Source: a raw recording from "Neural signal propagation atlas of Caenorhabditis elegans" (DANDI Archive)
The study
The authors activate single head neurons of C. elegans one at a time with light while imaging calcium across the head, to ask how activity propagates from each neuron to the others and how this compares with the anatomical wiring.

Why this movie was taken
It is one raw recording of many in that collection, not chosen for what it shows, and may be uneventful. An immobilized, awake young adult (AML462, wild-type background) expresses nuclear GCaMP6s (brighter = more calcium) and the light-activated actuator GUR-3/PRDX-2 throughout its neurons. Small spots are neuronal nuclei; much larger blobs are probably not neurons. Left: fluorescence. Right: dF/F against the first 7 s, orange up, blue down, saturating at +/-100%, each frame averaged with the one before. A two-photon spot was aimed at neuron AVEL at 7.3-7.8 s and 40.0-40.5 s; a ring marks the aim from 3 s before each pulse, red during it. Spinning-disk confocal, 2 volumes/s, 119 frames, 0-58.99 s; each frame is a maximum projection of about 25 planes, so depth is lost. No motion or bleaching correction: movement gives paired orange and blue edges, and a flash only during a pulse can be laser artefact. Orientation may be rotated or mirrored; scale not recorded.

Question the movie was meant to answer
Does calcium change in the targeted neuron or in other neurons after each pulse, in which direction, and when?

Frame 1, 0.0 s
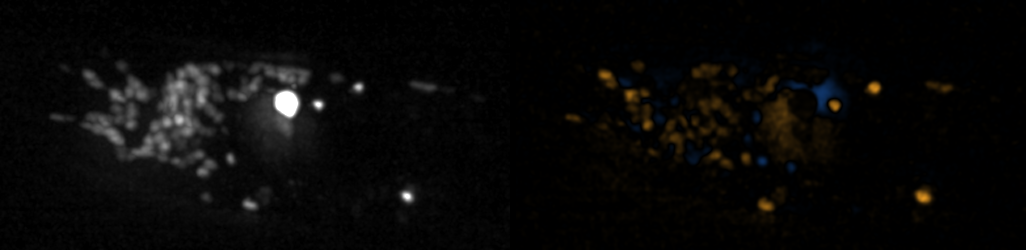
The head nervous system of an awake, immobilized *C. elegans* is at rest before stimulation. Its neuronal nuclei crowd into the head ganglia around the nerve ring, the neuropil where most of these cells exchange signals through chemical synapses, gap junctions and neuropeptides. The sparser nuclei beyond the dense cluster probably belong to neurons farther back, while the very large, saturated body is probably not a neuron.

Nuclear GCaMP6s reports calcium that follows each neuron's depolarization, smoothed over seconds. From other work, AVE is a premotor interneuron that, with AVA and AVD, is thought to promote backward movement by driving A-type motor neurons (PMC3788333). Light acting through GUR-3/PRDX-2 should depolarize AVEL, testing whether it recruits or suppresses its partners.

No pulse has been given, so the present differences are not evoked. Many head nuclei and several isolated ones sit above their own 7 s mean, while a few near the large body sit below it, and the glow around that body changes too. So many cells, including the glow of a body that is probably not a neuron, are unlikely to share one calcium event. Which depths this single volume happened to sample is the likelier cause, so these differences should not be read as ongoing activity.

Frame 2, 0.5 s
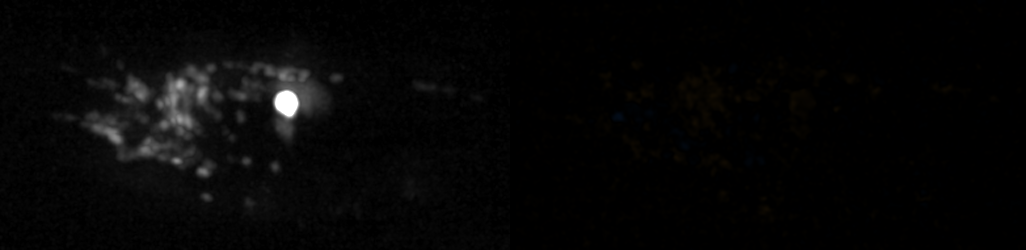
The head neurons are at their pre-stimulus baseline, with no convincing change in calcium. Almost every nucleus now sits close to its own 7 s mean, leaving only faint, scattered differences no larger than noise. AVEL's first pulse is still almost 7 s away, so nothing here can be evoked.

The apparent change since the first frame is too abrupt to be physiology. Several bright isolated nuclei behind and beside the main ganglia vanish almost completely within half a second, while the glow around the large body changes sides. Nuclear GCaMP6s normally takes seconds to dim after calcium falls, and bleaching would be gradual. Most likely the two volumes sampled different depth ranges, so different neurons entered each projection.

The quiet map now is the better reference for judging AVEL and its partners.

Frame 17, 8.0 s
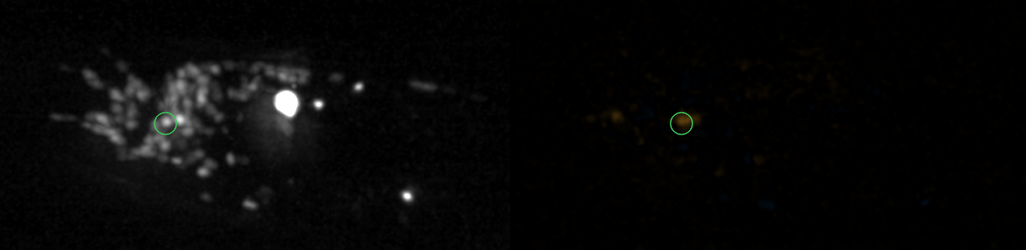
AVEL's calcium is starting to rise in response to the first pulse. Its nucleus is about 30% brighter in the volume begun at 8.0 s, after the light ended, than early in the baseline, and had barely changed by 7.0 s. This fits GUR-3/PRDX-2 depolarizing the cell and calcium entering. Because that volume was collected with the laser off, the brightening is not simply laser artefact, although a sustained rise must confirm it.

The nucleus touching AVEL on its posterior side also brightens. It could be a coupled partner, but it fluctuated by about 20% before the pulse, and it may have caught stray excitation or blurred light from AVEL. Two more anterior nuclei had already risen by 7.0 s, climbing from about 4-5 s, so their activity is spontaneous, not driven by AVEL. The rest of the head stays near baseline, with no broad recruitment yet.

The isolated posterior nuclei repeatedly vanish and return at unchanged brightness. Successive volumes therefore alternate in depth coverage, which the averaged dF/F largely cancels.

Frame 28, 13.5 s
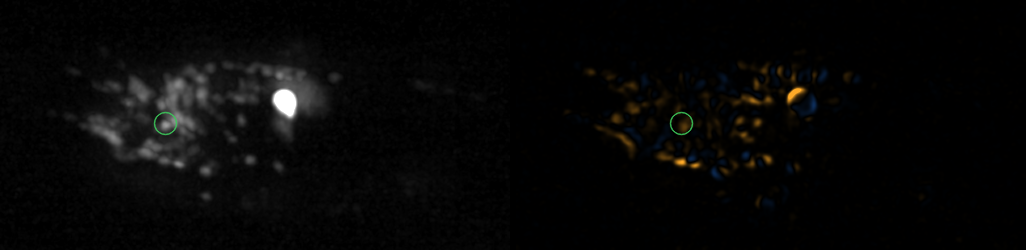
AVEL stays active after the pulse: its nucleus holds an excess of about 30-40% from 8.0 to 13.5 s, nearly 6 s after the light ended. This outlasts any laser flash, so it supports a real calcium rise driven by GUR-3/PRDX-2, although the slow nuclear signal may outlast the depolarization itself.

A small, dim nucleus well behind AVEL, lying between an oval and a round nucleus at the ganglion edge, brightens with it. It is about four times its resting level by 8.5 s, stays high through 10.5 s and fades between 11.5 and 13.5 s. Its rise precedes any head movement and it is several cell widths from the laser's aim, so displacement and direct excitation explain it poorly. It could be a neuron downstream of AVEL, directly or through intermediates, but one trial cannot exclude coincidence. The nucleus touching AVEL rises only briefly and is back near baseline by 12 s. The two anterior nuclei strengthen further around 9 s, continuing an event that began before the pulse.

The head first shifts at 10.5-11.0 s, is back by 11.5 s and shifts again from 13.0 s, giving paired rises and falls even around the large body. Most widespread changes now are therefore displacement, not recruitment. Muscle contraction probably moves the tissue; whether AVEL's reversal circuit drives it remains a guess.

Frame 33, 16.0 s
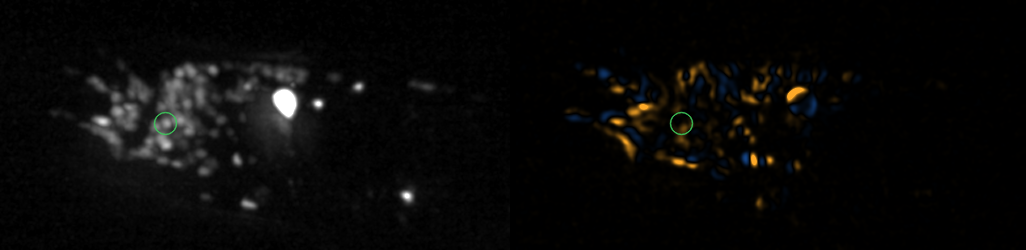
The head holds the position it took around 13.0-14.0 s, probably because the muscles keep a new level of tension. Paired rises and falls persist with little change through 16.0 s, including around the large body, so most of this pattern is displaced tissue rather than recruited neurons.

AVEL's response is waning but not gone. Followed as it moves, its nucleus is still about 20% above baseline at 16.0 s, 8 s after the pulse, down from 30-40%. Its excess covers only the posterior part of the aimed spot because the nucleus has shifted as well as dimmed.

Two other neurons are active. The small pair ahead of AVEL stands out from 14.0 s, but its rounder nucleus is one of the anterior cells already rising before the pulse and now about twice its starting brightness. Only the elongated partner is newly bright, and its brightness may depend on head position. One small nucleus on the ganglion border beside AVEL brightens steadily from about 11 s and has nearly doubled by 15.5 s. It does so whichever depths are sampled and while the head is almost still, so its calcium is probably rising. It started more than 3 s after the pulse, which could be slow or indirect signalling, but spontaneous activity is at least as likely.

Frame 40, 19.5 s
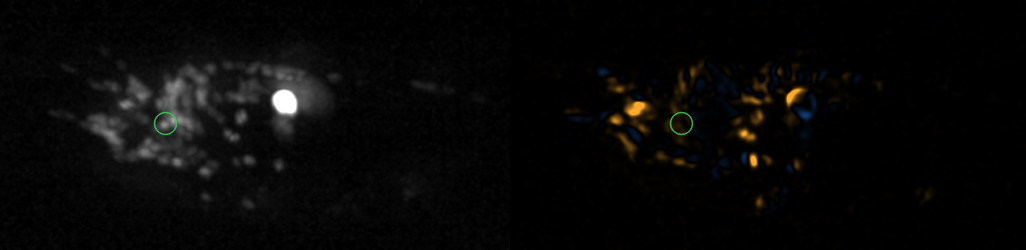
A new group of neurons switches on as AVEL's response fades. The two touching nuclei between AVEL and the large body roughly double between 17.0 and 18.5 s, and their neighbour toward that body also brightens sharply at 17.5-18.0 s. The head is nearly still then and the rise appears at both depth coverages, so this is probably real calcium, in cells that may be coupled or share an input.

The small pair ahead of AVEL keeps climbing, its rounder nucleus reaching about three times its starting brightness by 19.0 s. The small border nucleus beside AVEL does the opposite: it peaks at 16.5-17.0 s and is back near its starting level by about 19 s, with the head still displaced, so it had a brief event of its own.

AVEL is fading but not finished. Its nucleus remains about 15% above baseline at 19.0 s, less than half its early excess, nearly 12 s after the light. The tissue eases slightly around 19.0 s, which weakens many paired edges.

The new rises begin about 10 s after the pulse and grow while AVEL fades, so continued fast drive from AVEL is unlikely. Slow peptide signalling is possible, but spontaneous activity remains at least as plausible.

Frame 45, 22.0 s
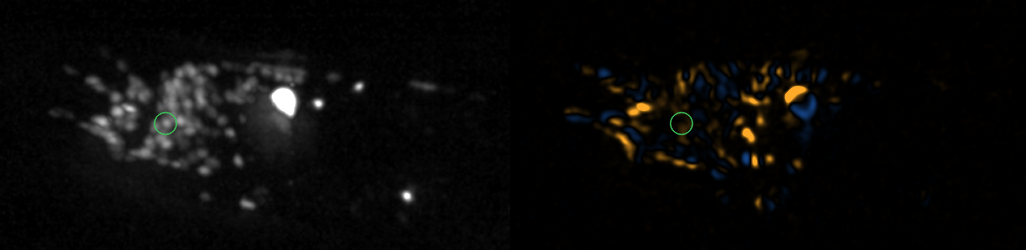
AVEL is close to its pre-pulse calcium level, with only about a 10% excess more than 12 s after the light, so its first response is nearly over. Other neurons stay elevated without it.

The head returns close to its baseline position between 20.5 and 21.0 s, when the paired edges weaken across the ganglia and around the large body, then moves off again from 21.5 s, probably because muscle tension is fluctuating. At 21.0 s, with the head almost back in place, the small pair ahead of AVEL and the two touching nuclei between AVEL and the large body remain clearly raised, which favours real calcium activity in both groups. In the pair, the rounder nucleus holds nearly three times its starting brightness there, while the elongated one looks bright mainly when the head is displaced, so its true calcium is less certain. The neighbours of the touching nuclei at the ganglion edge keep a rise-fall pair, probably from local tissue deformation.

Their persistence suggests ongoing spontaneous network activity; a slow effect of AVEL remains possible but unproven.

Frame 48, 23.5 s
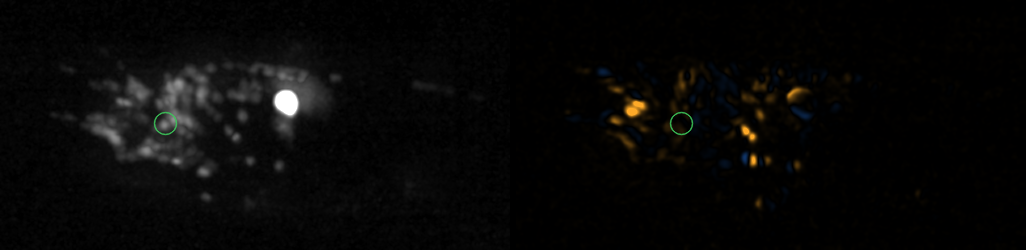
The head relaxes back toward its baseline position between 22.5 and 23.5 s, probably as muscle tension eases. Paired rises and falls weaken across the ganglia and around the large body, which makes the remaining calcium signals easier to trust. AVEL stays near baseline, with no renewed response.

The small pair ahead of AVEL remains strongly raised. Its rounder nucleus brightens further by 23.0 s, to more than three times its starting level, with the head nearly back in place, so its calcium is still climbing. Its elongated neighbour dims sharply at the same moment, but it made the same swing when the head eased and moved off between 20 and 22 s. That change therefore follows head position, and probably depth, rather than a separate calcium time course.

The two touching nuclei between AVEL and the large body also stay raised as displacement fades, supporting sustained calcium there. The adjacent ganglion-edge pair keeps its matching decrease, so local deformation persists. With AVEL quiet, ongoing spontaneous activity remains the simplest explanation; one trial cannot rule out slow signalling from AVEL.

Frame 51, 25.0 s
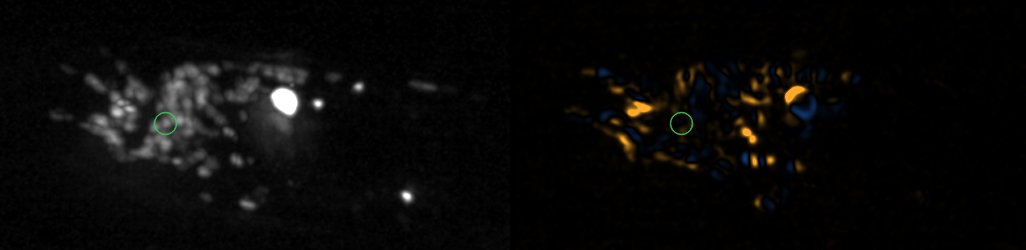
The head muscles probably tighten again, because the tissue moves off abruptly between 23.5 and 24.0 s and then holds its new position to 25.0 s. The tissue is deforming rather than sliding as one piece: the large body gains signal on its anterior side and loses it behind, while nuclei at the nearby ganglion edge show the opposite order. Rises that strengthen among these edge nuclei and along the anterior ganglion border are thus mostly displacement, not new recruitment.

The two touching nuclei between AVEL and the large body stay strongly raised before and after the shift, still without a clear matching decrease, which strengthens the case for sustained calcium. The small pair ahead of AVEL also stays high. Its rounder nucleus keeps the same brightness from 23.0 to 25.0 s despite the movement, as sustained calcium should, while the elongated one brightens again with the displacement.

AVEL remains near baseline, so neither its continued activity nor a second response explains these signals.

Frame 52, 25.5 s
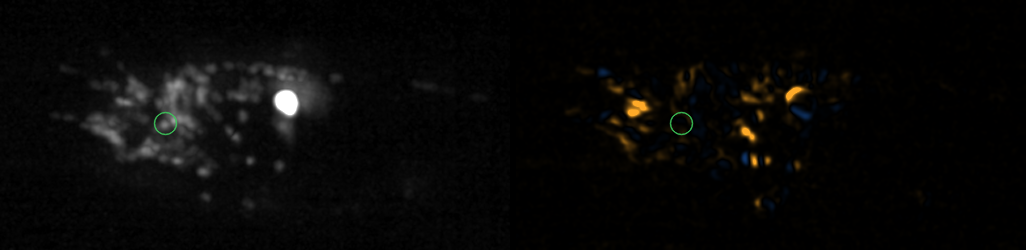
The head circuit shows no new response: AVEL stays near its pre-pulse calcium level about 18 s after the light ended, and no other group is newly recruited. The head muscles probably ease at 25.5 s. The large body is back almost at its baseline position in that volume, although the averaged dF/F still carries paired edges from the displaced position half a second earlier.

Ahead of AVEL, the bright round nucleus disappears from the single volume within half a second, along with the isolated posterior nuclei. Nuclear GCaMP6s could not decay that fast, so this is the alternating depth coverage and not these neurons falling silent. In the averaged dF/F, the small pair there remains strongly raised, as do the two touching nuclei between AVEL and the large body. Their sustained calcium with AVEL quiet still fits spontaneous activity best, although displacement probably contributes to its apparent size.

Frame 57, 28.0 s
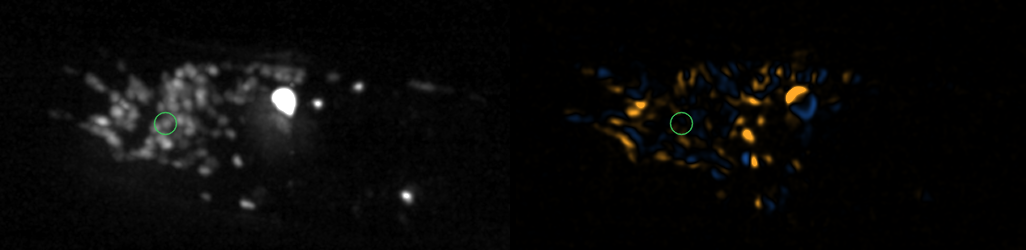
The head muscles probably relax and then tighten again: the tissue lies close to its baseline position from 26.0 to 27.0 s, starts moving at 27.5 s and is clearly displaced by 28.0 s. The burst of paired rises and falls across the ganglia and around the large body at 28.0 s is therefore mostly movement, not new recruitment.

The still interval gives a cleaner view of calcium. The two touching nuclei between AVEL and the large body stay strongly raised at a nearly constant level, with no matching decrease, which is good evidence for sustained calcium in both. A few nuclei just ahead of the large body also hold a weaker, steady rise. The small pair ahead of AVEL remains raised but shrinks in extent by 27.0 s, so its calcium may be starting to fall, though lost displacement could account for this.

AVEL stays at baseline about 20 s after the light, so ongoing spontaneous activity remains the simplest explanation.

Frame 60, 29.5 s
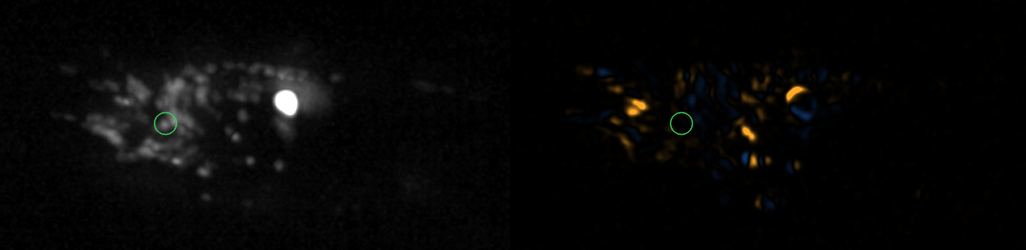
The head muscles probably ease again: displacement peaks around 28.5 s, then rises and falls weaken across the ganglia and around the large body by 29.5 s. Only part of the shift is undone, so the rise-fall pairs left at the ganglion edge are still mostly movement.

The small pair ahead of AVEL seems to do the opposite, with its excess strengthening at 29.0 and 29.5 s as movement signals fade. This is a brief fluctuation rather than a new rise: in volumes of similar depth coverage, its nuclei brighten from 28.0 to 29.0 s but dim from 28.5 to 29.5 s. The rounder nucleus also remains well below its level at 23-25 s, so its calcium is probably past its peak and falling slowly.

The two touching nuclei between AVEL and the large body stay strongly raised. AVEL shows only a faint flicker at 28.5 s and is at baseline by 29.5 s, so it is probably not driving this activity.

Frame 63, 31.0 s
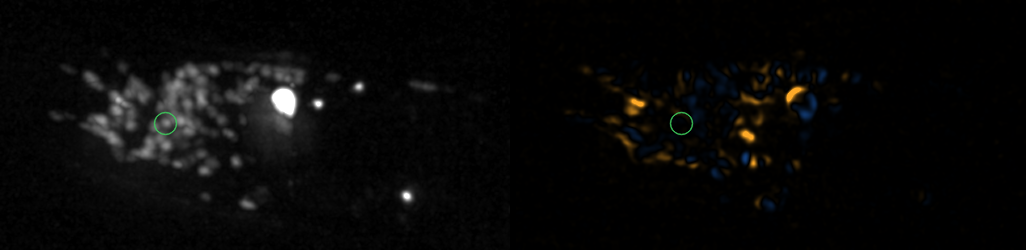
The head muscles probably ease and then tighten again. Displacement is smallest at 30.0 s, begins to grow at 30.5 s and is strong by 31.0 s, when paired rises and falls return around the large body and along the ganglion borders. The widespread changes now are thus mostly movement, not recruitment.

The quieter moment at 30.0 s separates the two touching nuclei between AVEL and the large body into distinct raised spots, neither with a clear matching decrease, so both probably hold elevated calcium. The small pair ahead of AVEL also stays raised through the still and moving phases, though its rounder nucleus is dimmer than at 23-25 s. A neighbour of the touching nuclei, toward the large body, gains a weak excess at 30.5 s that strengthens at 31.0 s. This cell has been moderately raised since about 17.5 s, so the strengthening with the shift is better read as sustained calcium plus displacement than as a new response.

AVEL remains at or just below its starting level more than 23 s after the light, leaving spontaneous activity the likelier source.

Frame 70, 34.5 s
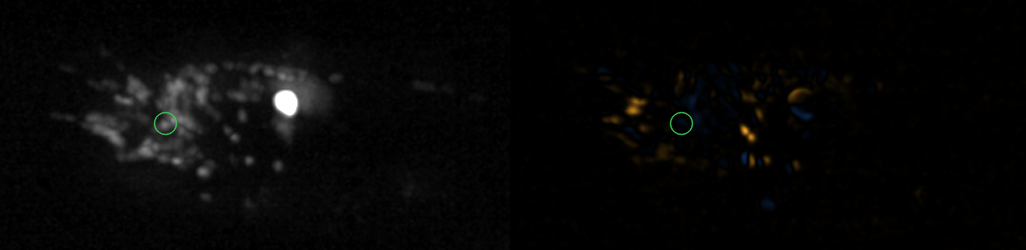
The two touching nuclei between AVEL and the large body are still raised and distinct but are slowly losing calcium. Both are dimmer by 34.0-34.5 s than at 28-32 s, at both depth coverages, with the head almost back in place. Their neighbour toward the large body keeps a weak excess after most of the shift is undone, which supports some calcium there. The small pair ahead of AVEL stays raised but is also declining.

The head muscles probably tighten once more and then relax: displacement peaks around 31.5 s, drops sharply by 33.0 s, holds through 34.0 s and weakens again at 34.5 s. The tissue does not fully return, since the large body and the ganglion-edge nuclei keep rise-fall pairs.

A faint, diffuse rise along the nearby ganglion border is too weak to call recruitment. AVEL now sits about 10% below its starting level, as does the nucleus touching it, while most other head nuclei have hardly changed. General bleaching is therefore an unlikely cause; falling calcium or a slight change of depth could explain it. AVEL's second pulse at 40.0 s should be judged against this lower level.

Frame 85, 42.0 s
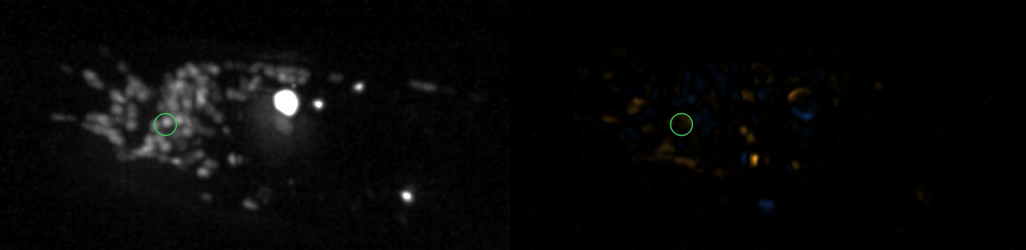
AVEL responds again, and the small nucleus well behind it responds with it. AVEL's nucleus is clearly brighter at 41.0 and 42.0 s than at 38.0 s in volumes of similar depth coverage, a gain of roughly 30% of its starting brightness. It had drifted 15-20% below its starting level before the pulse, so the same gain appears in dF/F as only a weak excess. By 42.0 s the laser has been off for 1.5 s, so this is probably calcium entering after GUR-3/PRDX-2 depolarized the cell.

The small nucleus between the oval and round cells at the ganglion edge begins to brighten at 40.5 s and is several times its resting level by 41.5-42.0 s. It rose the same way at 8.5 s, and had not done so at other times since. The head is still, and the decrease beside it existed before the pulse, so displacement does not explain it. Two rises within about a second of two pulses make this the best candidate for a neuron recruited by AVEL.

The raised band along the ganglion border near AVEL had strengthened by 37.0 s, before the light, and the small pair and the two touching nuclei had been losing calcium for seconds. None of these is recruited by this pulse.

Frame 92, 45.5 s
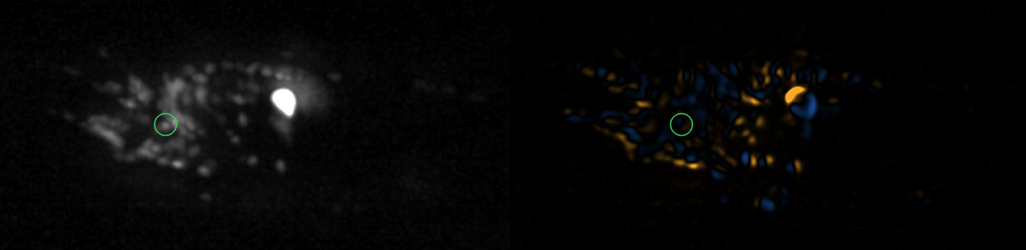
AVEL's second response outlasts the light by several seconds. Compared with its level just before the pulse, its nucleus is still raised by about 15-20% of its starting brightness at 44.0-45.5 s. Its dF/F looks flat only because that map compares it with the first 7 s, and AVEL had since drifted lower. The size and course so far resemble the first response.

The small nucleus well behind AVEL peaks at 41.5-42.5 s, dims through 43.5 and 44.5 s and is back at rest by 45.5 s where it can be separated from its bright neighbours. It lasts about as long as after the first pulse, so its calcium transient is shorter than AVEL's.

The head muscles probably contract: tissue begins shifting between 43.0 and 44.0 s and moves farther through 45.5 s, so paired changes spread across the ganglia and around the large body. The head also shifted about 3 s after the first pulse. AVEL's reversal circuit could contribute, but many shifts occurred without stimulation.

The two touching nuclei and their neighbour toward the large body brighten by 44.0 s, then mostly weaken by 45.5 s as displacement grows. That leaves room for a brief delayed calcium rise, but tissue tilt could explain it.

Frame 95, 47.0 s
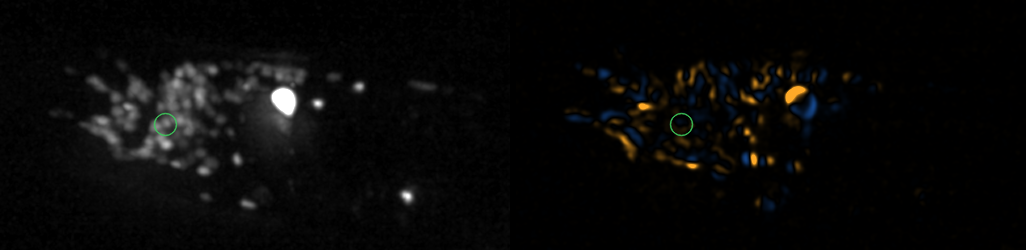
AVEL's second response is fading. Its nucleus dims from 46.0 to 47.0 s, but after following its movement it is still about 10-15% of its starting brightness above its level just before the pulse, more than 6 s after the light. This fits calcium falling slowly after the light-driven depolarization, although tilt could contribute.

The head muscles probably now hold a new tension: rise-fall pairs around the large body barely change, while those along the anterior ganglia strengthen slightly to 46.5 s and then settle. These widespread signals remain mostly displacement.

The small pair ahead of AVEL strengthens again at 46.0 s and stays high, about 5.5 s after the light. Its rounder nucleus brightens by about half between 45.0 and 47.0 s while the head is already displaced and steady, so some of the rise is probably calcium. After the first pulse, however, that nucleus was already climbing before the light, so the two trials do not match and no link to AVEL is shown. The nuclei along the border beside AVEL, raised since about 35 s, begin to dim from 45-46 s.

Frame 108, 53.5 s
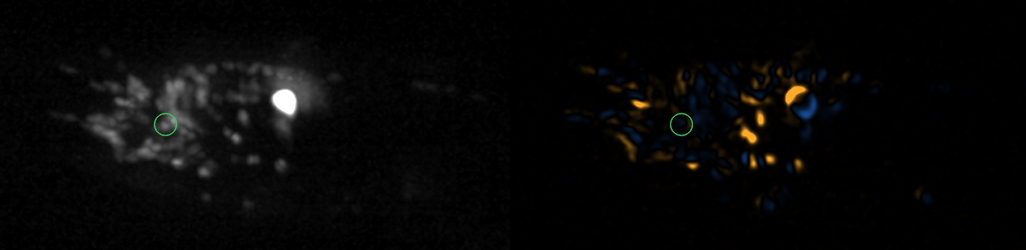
The two touching nuclei between AVEL and the large body, together with their neighbour toward that body, show one of the clearest calcium rises in the recording. All three strengthen gradually from about 49.0 s to 53.5 s, first the neighbour and the more anterior touching nucleus, then the more posterior one. They gain no matching decreases, and most of the climb comes before the head starts to jitter at 52.0 s, so displacement explains it poorly.

This near-joint rise suggests electrical coupling or shared input, as in their joint rise at 17-20 s. The small pair ahead of AVEL peaks earlier, around 49-51 s, and is dimmer by 53 s, so it does not share this drive.

AVEL meanwhile returns to its level just before the second pulse by about 50-51 s, some 10 s after the light. The climb starts about 8.5 s after the pulse, so fast synaptic drive is unlikely. The touching nuclei also rose about 10 s after the first pulse, leaving slow peptide or indirect signalling possible. However, they were active before the second pulse, so a recurring spontaneous rhythm remains equally plausible.

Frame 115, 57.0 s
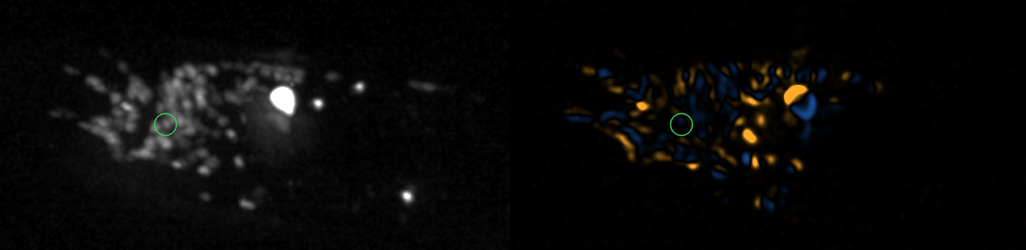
The two touching nuclei stay strongly raised, and their neighbour toward the large body probably stays active with them. The neighbour's excess appears to shrink from 53.5 s to a weak, diffuse rise at 56.0 s, recovering only partly by 57.0 s. But only volumes of one depth coverage show it dimming; in the other it keeps nearly all its brightness through 57.5 s. A real fall in calcium would appear in both, so the nucleus has more likely moved partly out of one depth range. The case for shared drive or coupling among the three therefore stands.

The head muscles probably ease around 55.5-56.0 s and tighten again by 56.5 s: rises and falls around the large body and across the ganglia fade and rebound together. The small pair ahead of AVEL follows the same sequence, so its change here is not clear calcium.

AVEL sits about 20-25% below its starting level almost 17 s after its pulse, close to or just under where it was before that pulse. The nucleus touching it has dropped similarly, while most other head nuclei have hardly changed, so general bleaching is a poor explanation. Lower calcium in both cells, local bleaching by the pulses, or a slight change of depth are all possible.

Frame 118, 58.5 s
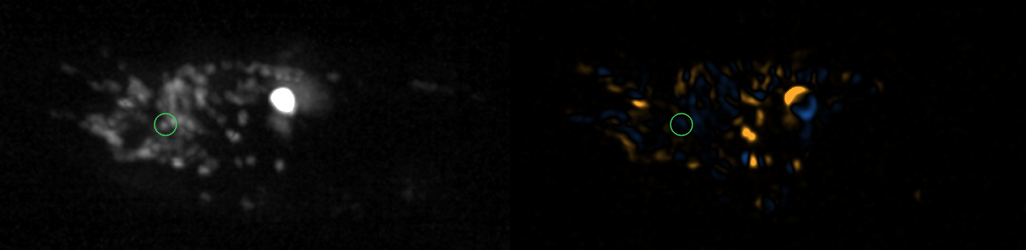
AVEL is quiet as the recording nears its end: about 18 s after its second pulse, its nucleus stays near its level just before that pulse, below where it started. The head muscles probably ease at 57.5-58.0 s and tighten again at 58.5 s, when the large body is fully displaced once more.

The two touching nuclei stay raised through this relaxation and separate into distinct spots. In volumes of matched depth coverage, the more posterior one dims from 57.5 to 58.5 s while the more anterior one brightens. The exchange coincides with the renewed shift, so it is probably displacement or tilt rather than diverging calcium. Their neighbour toward the large body keeps a weak excess. The small pair ahead of AVEL weakens along with the displacement, so a calcium fall there is uncertain.

Overall, both pulses raised calcium in AVEL, by a similar amount above its level just before each one. One small nucleus well behind AVEL rose briefly within about a second of each pulse and is the only distant neuron tied convincingly to both. The sustained activity elsewhere is most simply spontaneous, although slow signalling remains possible.

